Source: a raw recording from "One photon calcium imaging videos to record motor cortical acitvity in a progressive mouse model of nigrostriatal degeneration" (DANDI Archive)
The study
The authors image primary motor cortex (M1) repeatedly in freely moving MitoPark mice, which gradually lose nigrostriatal dopamine neurons, and in controls during a reach-to-grasp task, to ask how cortical activity and skilled movement change as striatal dopamine declines.

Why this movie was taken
It is one of many longitudinal sessions, not chosen for its content: control (non-parkinsonian) mouse ncb1818, 16-week age point. Excitatory neurons express viral CaMKII-GCaMP6f (brighter when calcium rises as a neuron fires); cells are listed as layer 5 intratelencephalic (IT). M1 is seen from the side through a prism GRIN lens with a head-mounted one-photon microscope at 20 Hz. Left: fluorescence at fixed contrast, with out-of-focus glow; any blood vessels look dark. Right: same field, local dF/F minus its 25 px blur, zeroed at each pixel's 25th percentile, -0.3% (black) to +3.7% (white); active neurons appear as bright spots, but vessel edges can show with motion or width changes. Seven raw frames are averaged per frame (0.35 s); the clip covers 0 to 59.45 s of a longer session. No motion or bleaching correction was applied here. Reach times and scale are not given; the view may be rotated or mirrored.

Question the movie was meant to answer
Which M1 cells change their calcium signal during this session, when, and where in the field?

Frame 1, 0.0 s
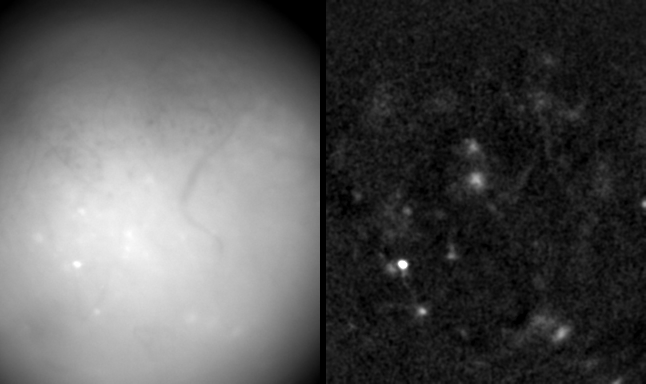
These are excitatory neurons of mouse motor cortex, listed as layer 5 intratelencephalic cells, which in general project to other cortical areas and to striatum and help shape skilled reaching. When such a neuron fires, calcium enters through voltage-gated channels and binds GCaMP6f. The indicator rises within tens to hundreds of milliseconds and decays over roughly a second or less after a brief burst, so each flash reports recent spiking rather than single spikes. Dopamine normally modulates this circuit, both within cortex and through the basal ganglia. This control mouse supplies the intact reference against which MitoPark animals are compared.

At the start, activity is sparse: a handful of cells stand above their own low-signal level while most of the field is quiet. One compact soma is by far the most active and saturates the dF/F scale, with a dimmer neighbour touching it and a faint thread, possibly a dendrite, running toward another active cell. Two softer-edged sources near the bend of the blood vessel, and a pair farther away, are also raised; their blur suggests they lie out of focus. The diffuse raw glow probably mixes neuropil and deeper cells. A single frame cannot show whether these signals are rising or decaying, or whether the animal is reaching.

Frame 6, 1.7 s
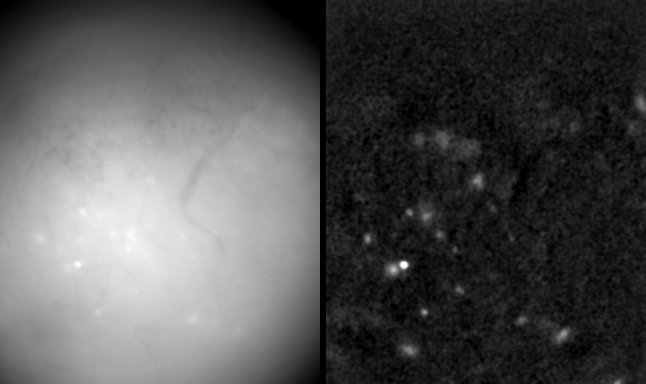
Activity is passing between cells rather than rising across the whole field: several neurons start a calcium rise as others decay, suggesting staggered firing in a small set of cells. The touching neighbour of the brightest soma strengthens by 1.4 to 1.7 s, while that soma shrinks in the raw view. It is therefore probably decaying, although it still saturates dF/F. The soft source near the vessel bend fades gradually, consistent with indicator decay after spiking slows.

New signals appear at different times: a small cell near the field's centre-left by 0.7 to 1.0 s, a blurred source beside it and a cell farther left by 1.4 s, then a lower-left cell and one at the far edge, clearest at 1.7 s. A diffuse cluster above the bend also emerges, probably from out-of-focus cells.

The thread below the brightest soma fades by about 1.4 s, ahead of the soma. The tissue barely moves meanwhile, so motion is a poor explanation. In visual cortex, calcium events in layer 5 dendrites rise and decay faster than in the soma (PMC6974354), so a dendrite remains the likelier reading, although other faint lines flicker along vessels.

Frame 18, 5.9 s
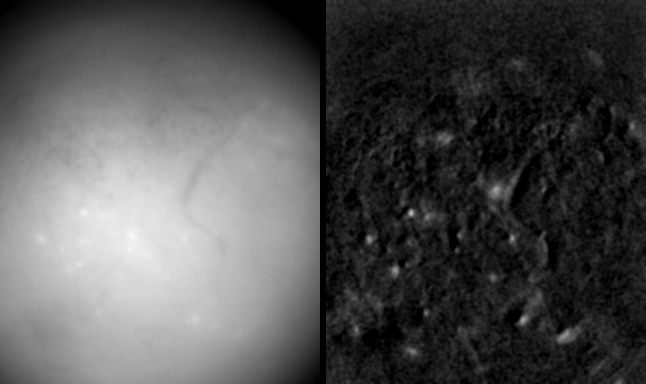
The most active soma winds down: its dF/F leaves saturation after 2.4 s and nears background by 5.2 s. That is slower than one brief GCaMP6f transient, so its spiking probably tapered rather than stopped at once. Its touching neighbour outlasts it, staying strong to about 3.8 s, which supports two separate neurons. The lower-left cell climbs until about 3.1 to 3.8 s, then fades.

The cluster above the vessel bend resolves into one dominant source with two events, near 2.4 s and again at 4.5 to 5.2 s, while its flanks fade. This suggests repeated bursts in one blurred cell, or in a few overlapping ones. A more distant diffuse source also rises by 5.2 s.

At 5.9 s the tissue shifts slightly, edging vessels and somata with paired light and dark borders, perhaps because the mouse moved. The new glow beside the bend may include real firing, but neither it nor the sharpened small cell is yet a secure calcium event.

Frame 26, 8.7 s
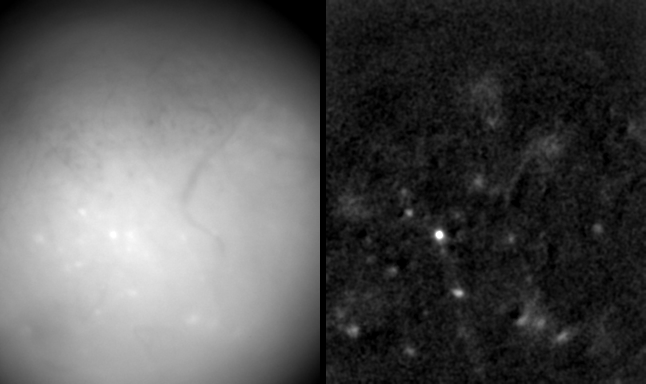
Activity hands over again: the source beside the vessel bend winds down while two previously quiet cells farther left and below switch on. The clearest recruit is a compact soma, faint at 7.7 s, that saturates dF/F by 8.4 s and now stands out in the raw view. A rise that fast and large suggests a burst of closely spaced spikes. A second cell below it is already raised at 7.7 s and strengthens by 8.7 s. The faint strand between them persists after most motion edges subside, so a neurite is possible, but overlapping glow could also explain it. Near-coincident onset alone does not show that they are connected.

The bend source peaks near 6.3 s and fades as the tissue settles, making real firing more likely than motion alone; a smaller source beside it outlasts it. A blurred cell farther above peaks around 7.0 to 7.3 s, then declines. The small cell questioned at 5.9 s remains raised throughout, so motion alone does not explain its signal.

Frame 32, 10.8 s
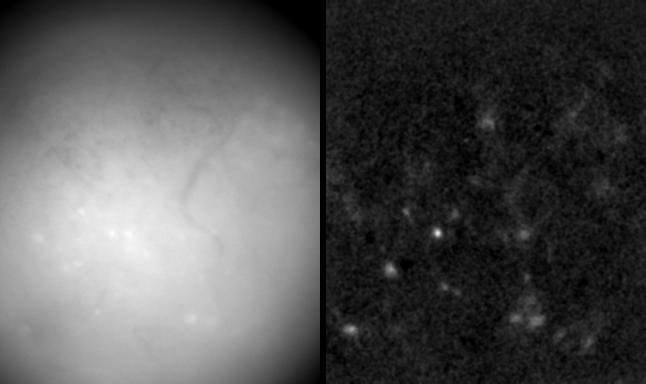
The pair recruited near 8.4 s winds down at different rates while two cells toward the lower left take over. The lower partner fades steadily from 8.7 s and is nearly gone by 10.5 s. The saturated soma stays strong to about 9.4 s, then shrinks but still stands out at 10.8 s, so its spiking probably tapered rather than ending in one burst. The strand between them is lost by 9.4 s with the soma still saturated. Overlapping glow could fade this way, but so could a dendrite, since in visual cortex layer 5 calcium events end sooner in dendrites than in somata (PMC6974354). The strand therefore stays undecided.

To their lower left, the neuron that touched the dominant soma at 0 s climbs gradually from 9.8 to 10.8 s, suggesting sustained or repeated spiking. The far lower-left cell stays raised with only small fluctuations. The lower-right cluster stays active, strongest near 9.4 to 9.8 s, while its neighbour fades.

A blurred source near the lower vessel emerges by 10.5 s. The tissue shifts slightly at 10.8 s, so the newly compact spot in the upper field remains uncertain, as does a small spot appearing beside the faded partner.

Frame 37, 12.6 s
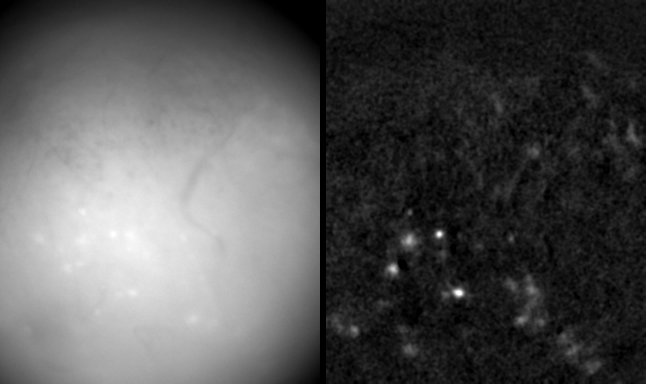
The pair that fired near 8.4 s fires strongly again, both members within the same second. The upper soma rebounds, and its lower partner, nearly silent at 10.5 s, climbs from faint at 10.8 s to saturated dF/F by 11.5 s and stays bright in the raw view, probably a burst followed by continued spiking. The upper soma stays at its peak from about 11.5 to 12.2 s, so its earlier decline was a lull between bouts. Two shared bouts within four seconds make common input or a connection more plausible than a single coincidence did, but neither is shown. A faint strand between the two returns at 11.5 s; a neurite and overlapping glow remain about equally likely. The small spot beside the partner brightens briefly near 12.2 s.

To their left, a blurred source rises more slowly from 11.5 to 12.6 s, suggesting building activity in an out-of-focus cell. The lower-left neuron stays active while the far lower-left one weakens. The source near the lower vessel peaks around 11.2 s and fades by 11.9 s. In the lower-right cluster, the upper part strengthens late, as do sources beyond it, though tissue motion at 12.2 s leaves their exact timing uncertain.

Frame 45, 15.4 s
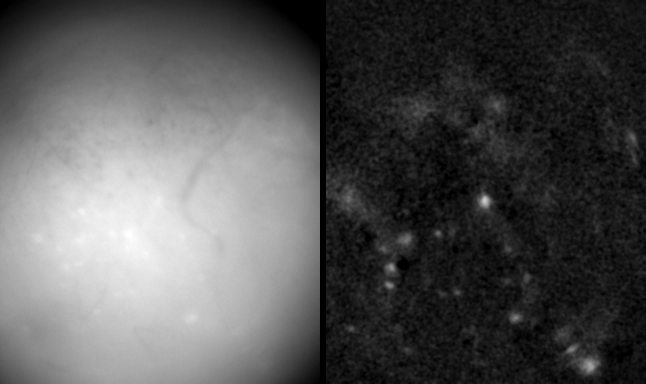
The pair that fired strongly around 11.5 s winds down together while a source just left of the vessel bend takes over. The upper soma and its lower partner both leave saturation by 13.6 s and are faint by 15.0 s, consistent with less spiking followed by indicator decay. The blurred source to their left peaks near 13.6 to 14.3 s, then falls.

The source by the bend emerges at 13.6 s, climbs to a peak near 15.0 s and remains strong at 15.4 s. This slow climb suggests accumulating spikes rather than one burst. Tissue motion at 14.3 s cannot explain it, because the rise begins earlier and persists after the vessel edges settle.

The lower-right cluster narrows to one fading cell, while a cell farther beyond it strengthens from 14.0 s. A small cell appears below the still-active lower-left neuron at 15.4 s. Broad glow at the far left and in the upper field probably reflects neuropil or out-of-focus cells, though blood-volume or focus changes could contribute.

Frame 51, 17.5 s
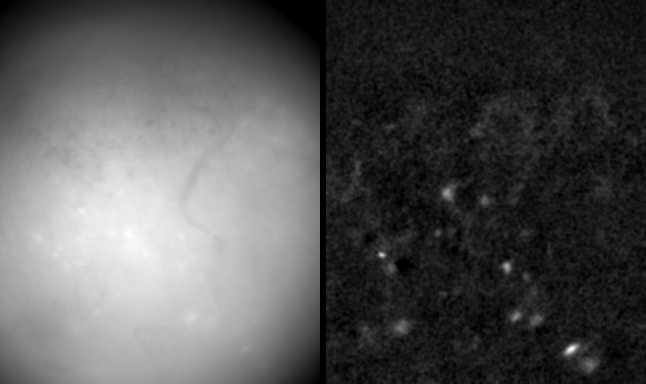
The source left of the vessel bend winds down as other neurons take over in sequence, so population activity stays sparse while its membership changes. That source fades steadily after 15.4 s but is still faintly raised at 17.5 s, longer than a single brief GCaMP6f transient, so its spiking probably tapered.

A cell to its lower right rises and falls between about 16.1 and 17.1 s. As it fades, a compact soma below it switches on at 17.1 s, and a softer source left of the bend starts to climb. A small cell just above the fading lower-left neuron jumps from faint to bright by 17.5 s and also appears in the raw view, probably reflecting a short burst.

At the lower right, the elongated cell strengthens from 16.1 s and saturates dF/F while its touching neighbour declines, which supports separate neurons. Another pair nearby becomes co-active. The small cell that appeared at 15.4 s is nearly gone by 15.7 s, so its event was brief.

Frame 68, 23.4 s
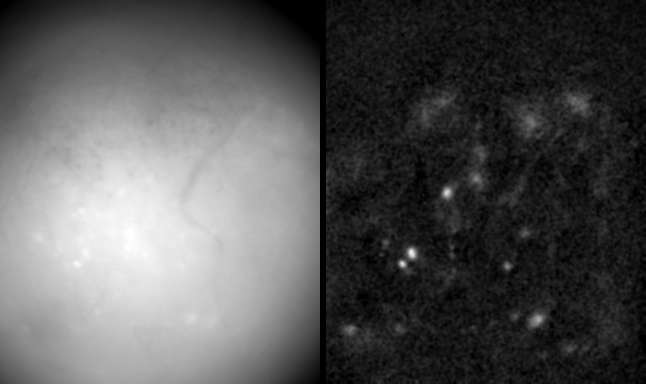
Several neurons fire in repeated bouts while others take over, so the active set changes but stays sparse. The upper soma of the pair that fired near 8.4 and 11.5 s jumps from faint to saturated dF/F by 18.2 s and falls by 19.6 s. Its lower partner stays silent this time, so their firing is not locked. The compact soma that switched on at 17.1 s dims near 19.6 s, then saturates from 20.3 to 22.4 s, suggesting a stronger second bout. The source left of the bend peaks near 18.2 s, fades, then peaks again at 22.0 s and persists at 23.4 s.

At the lower left, the soma that dominated at 0 s ends about 14 s of silence, rising from 20.6 s to saturation by 21.3 to 21.7 s. From about 20.6 to 21.4 s a thin process extends below it along the path of the thread seen at 0 s, and a parallel one leaves the compact soma. Both appear as their somata fire and keep the same slant, as dendrites filling with calcium would. The lower-left soma fades as a close neighbour brightens at 23.4 s.

The elongated lower-right cell winds down, while the right member of the nearby pair outlasts its partner. Broad patches in the upper field are probably out-of-focus cells or neuropil, though blood volume could contribute.

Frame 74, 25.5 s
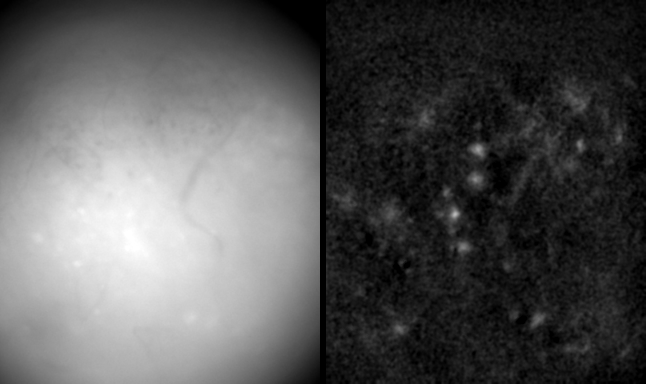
Activity leaves the lower-left cluster and builds in a loose column of neurons left of the vessel bend. The two lower-left somata each halve in about 0.7 s and are near their dF/F zero by 25.2 s, a pace consistent with GCaMP6f decay once spiking largely stops. The one that dominated at 0 s still looks bright in the raw view at 25.5 s. Its local raw signal is nearly three times that of its silence before 20 s, so residual calcium or low-rate firing is likelier than resting brightness alone.

In the column, the second source from the top leads, climbing from about 22.4 s. The uppermost follows from 23.4 s, and both peak near 24.5 s and then decline. The compact soma beside them fades, while a cell below it emerges at 24.5 s and another lower still by 25.2 s. Because the topmost cell is not first, there is no simple downward spread.

The broad upper-field patches subside over one to two seconds, compatible with out-of-focus activity decaying. Raw fluorescence of the whole field is also at its highest so far, up about 4%, which neuropil, blood or focus could each cause. The streak and dark area at the bend probably reflect vessel motion or width change.

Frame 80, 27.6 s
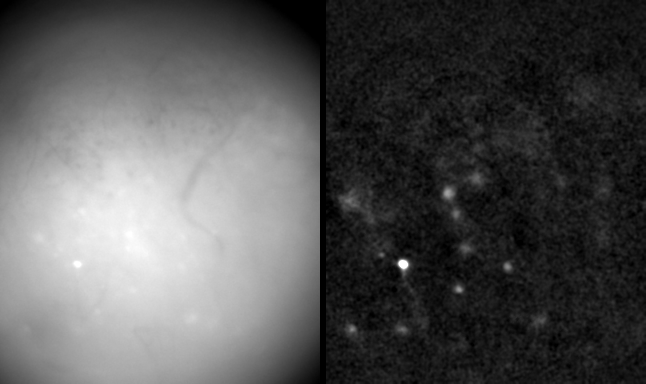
The lower-left soma that was quietening at 25.5 s now fires strongly, while the column left of the vessel bend winds down. Its dF/F goes from about zero at 25.9 s to saturated by 26.6 s, and it keeps brightening in the raw view through 27.6 s. A climb this long suggests sustained or repeated spiking rather than one brief burst. A thin process extends below it from about 26.6 s, strongest at 27.6 s. It is probably a dendrite filling with calcium, as it starts at the soma, does not follow the main vessel's edges, and repeats the path seen with this cell's bouts at 0 and 21 s.

In the column, the lower two neurons peak around 25.9 to 26.2 s and then fade with the upper pair. One member beside them recovers abruptly at 27.6 s, so the decline is not uniform.

Below the column, the lower partner of the 8.4 s pair switches on at 26.6 s and is dimming by 27.6 s. Its upper companion barely responds, so each member can fire without the other. Another soma to its right rises from 27.3 s. A far lower-left cell also becomes active. The upper-field glow subsides further.

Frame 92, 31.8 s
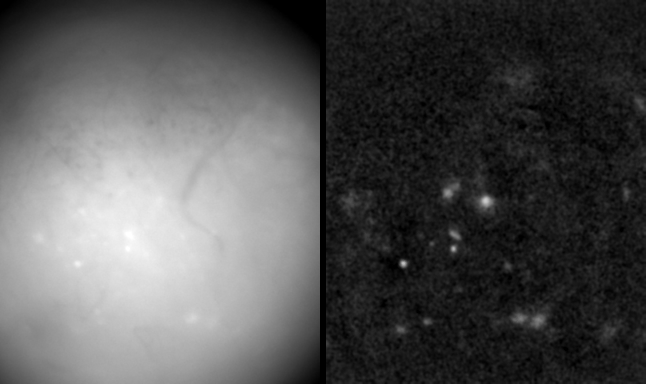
Several firing bouts taper at different rates while a new group of neurons switches on below and beside the column, so activity is again handed between small sets of cells. The lower-left soma's dF/F shrinks from about 28.7 s but levels off near 30.4 to 30.8 s and is still raised at 31.8 s. GCaMP6f decay alone should be faster and smoother, so some spiking probably continued. The process below it is no longer clear by 29.0 s with the soma still near saturation. This fits a dendrite, because in visual cortex calcium events in layer 5 dendrites are briefer than in the soma (PMC6974354).

The column neuron that recovered at 27.6 s saturates by 28.3 s, then fades as a touching neighbour becomes distinct. The soma right of the column peaks at 28.3 s and again near 29.7 s, probably two bursts, and is nearly silent by 31.8 s.

Two adjacent small sources light up in order: the lower is visible by 30.1 s, the upper only at 30.4 s. The lower one had also fired alone near 19.6 s, so these are probably two neurons with overlapping input rather than parts of one cell. A source nearer the vessel bend rises from 31.1 s as they dim. At the lower right, a second neuron joins its neighbour by 29.7 s.

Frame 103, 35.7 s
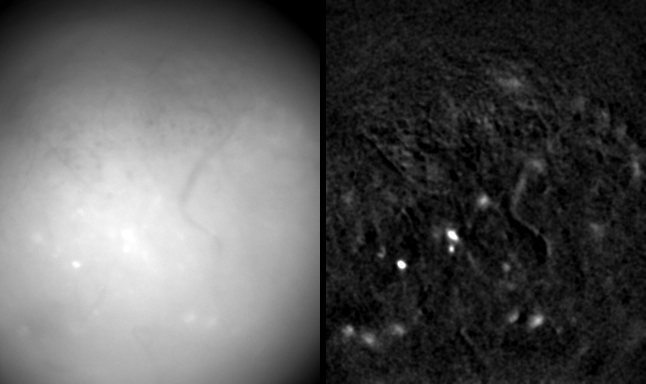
Firing passes among neighbouring neurons, several of which start new bouts after a lull. The lower-left soma completes its slow decline, reaching its dF/F zero by 33.6 to 34.3 s, though its raw signal stays above that of its long silence before 20 s, then saturates dF/F by 35.0 s. So rapid an onset suggests a fresh burst. During its lull a close neighbour fires, appearing at 33.2 s and fading after 34.3 s. Such alternation could reflect inhibition or separate inputs, but chance is also possible.

A soma below the vessel bend gives one well-resolved event: it rises by 32.5 s, saturates from about 32.9 to 33.9 s and decays over about two seconds, probably a short run of spikes. The source nearer the bend peaks near 32.2 s but remains partly raised.

The two adjacent small sources dim together, but the lower one recovers first, by 34.6 to 35.0 s, and the upper saturates only by 35.7 s. The lower leads as it did at 30.1 s, which again favours two neurons. Tissue motion at 35.7 s edges the vessel, so the new lower-left spots remain uncertain.

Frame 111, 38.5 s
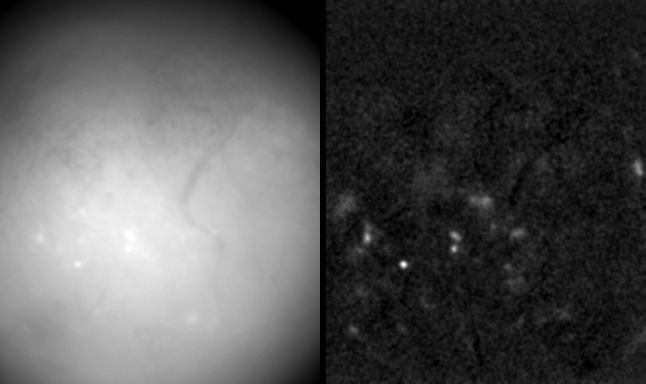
Most active neurons wind down together while a pair at the far left takes a brief turn, so firing stays sparse and is again handed over. The lower-left soma holds dF/F saturation through 37.4 s, then shrinks, suggesting sustained spiking that is now tapering. Of the two adjacent small sources, the upper falls quickly after 36.0 s while the lower holds and slightly outshines it by 38.1 s, which further supports two neurons.

The far-left pair appears by 36.7 s and peaks near 37.1 s. Its lower member then fades first, so the two probably share an onset but not the same spiking. A soma below the vessel bend peaks at 37.1 to 37.4 s and is faint by 38.1 s, probably a short burst.

The lower-left spots doubted at 35.7 s outlast the motion and fade gradually, favouring real calcium signals. At 38.5 s the source left of the bend returns broader, perhaps as two overlapping cells, and another softer source emerges below the bend.

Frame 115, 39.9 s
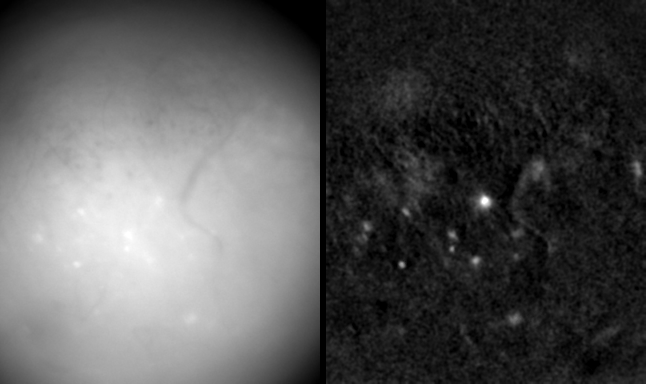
One neuron left of the vessel bend takes over as the most active cell while the lower-left soma and the two adjacent small sources keep winding down. The broad signal there at 38.5 s resolves: its right part climbs, saturates dF/F by 39.2 s and becomes visible in the raw view, while its left part fades. These opposite courses favour two overlapping neurons, the right one probably firing a sustained burst.

Other neurons have shorter bouts. A vertically stacked pair at the left strengthens at 38.8 s, its balance shifting to the upper member before both fade, and the softer source below the bend peaks at 38.8 to 39.2 s. A soma below and right of the two small sources switches on at 39.5 s, and a lower-right cell builds from 39.2 s.

Across the vessel, a blurred source is present from 38.8 s, before tissue motion edges the vessel at 39.9 s, so it is probably real. The broad upper-field glow growing then is less secure.

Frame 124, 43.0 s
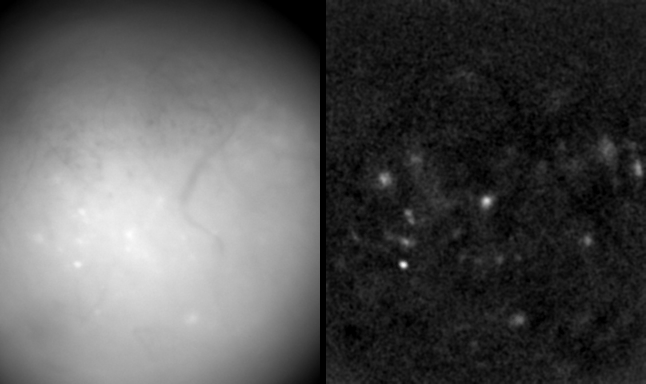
A mixed group of sharp and blurred neurons takes a turn while the dominant cell left of the vessel bend winds down. That cell saturates dF/F until about 41.6 s, then shrinks but is still raised at 43.0 s, so its spiking probably tapered.

The blurred source across the vessel strengthens to 40.9 s and outlasts the motion, confirming real activity. A second emerges on the opposite side by 40.6 s, peaks near 40.9 to 41.3 s, and both fade together. Overlapping bouts could mean shared input, but not necessarily connection. To the far left, another cell appears by 40.6 s, peaks near 41.3 to 41.6 s and decays slowly. The upper-field glow also persists after the tissue settles, favouring out-of-focus activity over motion alone.

The lower-left soma bottoms near 40.9 s, then saturates by 42.0 s, a fresh burst. A faint process appears below it at 42.0 s on the path seen at 27.6 s, as expected if calcium fills its dendrite early in each bout, though it is weak here. The neuron above it peaks with it but fades sooner. Toward the far right, two other sources emerge by 43.0 s.

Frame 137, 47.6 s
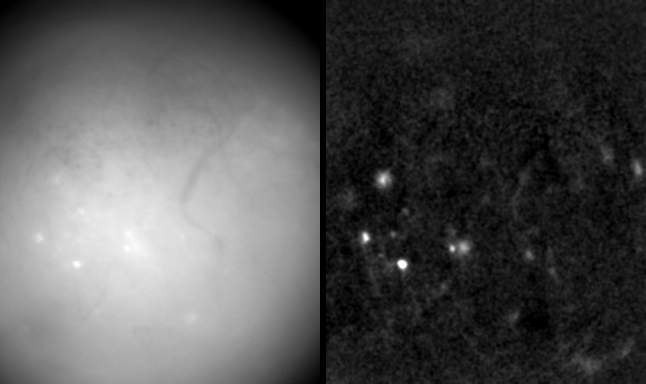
Firing drops to a brief low among the neurons at the left, then a new set of bouts begins. The lower-left soma decays to a faint remnant by 44.4 to 45.5 s, then saturates dF/F again by 46.2 s and stays strong, another fresh burst. While it is quiet, the broader source above and to its left, which was still fading at 43.7 s, climbs to saturation by 45.5 s and then declines slowly, so its earlier decay was only a lull.

A far-left neuron joins as the lower-left soma reactivates, dips at 46.9 s and saturates by 47.6 s, when it also stands out in the raw view. This suggests two bursts. A small cell between them fires only briefly. Nearer the field's centre, a diffuse glow at 46.9 s resolves into a compact source beside a softer one, probably two neurons at different depths.

The previously dominant cell left of the vessel bend fades out by 47.6 s. Vessel edges show from 46.2 s, so the lower-right glow remains uncertain.

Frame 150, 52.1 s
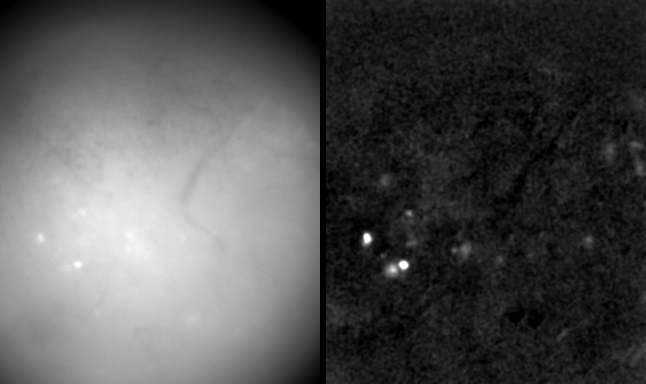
Two neurons at the left sustain their firing while much of the surrounding activity winds down. The lower-left soma has stayed near or at dF/F saturation since 46.2 s, and the far-left neuron stays bright throughout. Indicator decay alone should not last this long, so both probably keep spiking. From about 47.9 to 49.0 s a thin process extends below each soma, the two running roughly parallel, as apical dendrites of layer 5 neurons would in a side view. The one below the lower-left soma repeats the path seen at 21 and 27.6 s, which strengthens the dendrite reading. Both processes weaken after 49.3 s, with brief returns near 50 to 51 s, while the somata stay bright. Faster dendritic than somatic calcium decay, known from layer 5 of visual cortex (PMC6974354), could explain this, though a focus shift could contribute.

A softer neighbour touching the lower-left soma climbs steadily from about 46.5 s and is visible in the raw view by 52.1 s, suggesting accumulating spikes in a separate, slightly deeper or shallower cell. The central pair peaks near 48.3 to 49.0 s, then fades, as does the broad source above. A small cell between the two dominant somata fires only briefly near 50.4 s. A lower-right neuron active in many bouts before 37 s now shows as a dark patch, probably because it has fallen silent.

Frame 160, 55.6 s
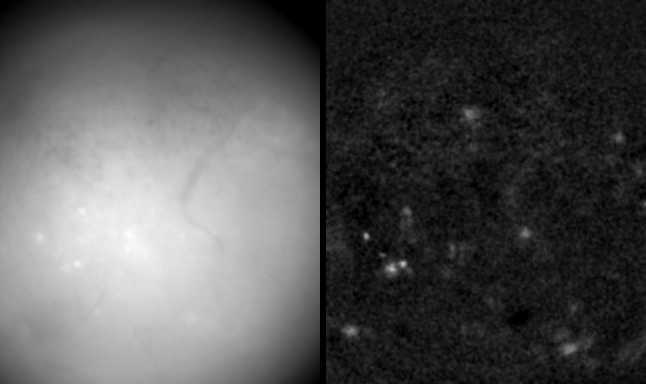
The two dominant neurons at the left finally wind down, while the softer neighbour of the lower-left soma reaches its peak and declines later. Both somata shrink out of dF/F saturation over about three seconds, slower than indicator decay after an abrupt stop, so their spiking probably tapered. The neighbour peaks near 53.2 s, after the soma has begun to weaken, then fades less. It matches the soma by 54.6 s and slightly outshines it by 55.6 s, strengthening the case for two separate neurons.

Shorter bouts fill the gap. The small cell between them fires again by 53.9 s and is nearly gone by 55.6 s. The broad source above swells from 53.2 s, peaks near 53.9 s and fades slowly, consistent with an out-of-focus cell or local neuropil. A compact source left of the vessel bend brightens only around 52.8 to 53.2 s, and the central pair fades after that.

Activity then becomes more scattered: a lower-right source builds from 53.9 s, and by 55.6 s a far lower-left cell, a blurred upper-field source and one beside the lower vessel are newly raised. Vessel edges stay quiet, favouring real calcium signals over motion.

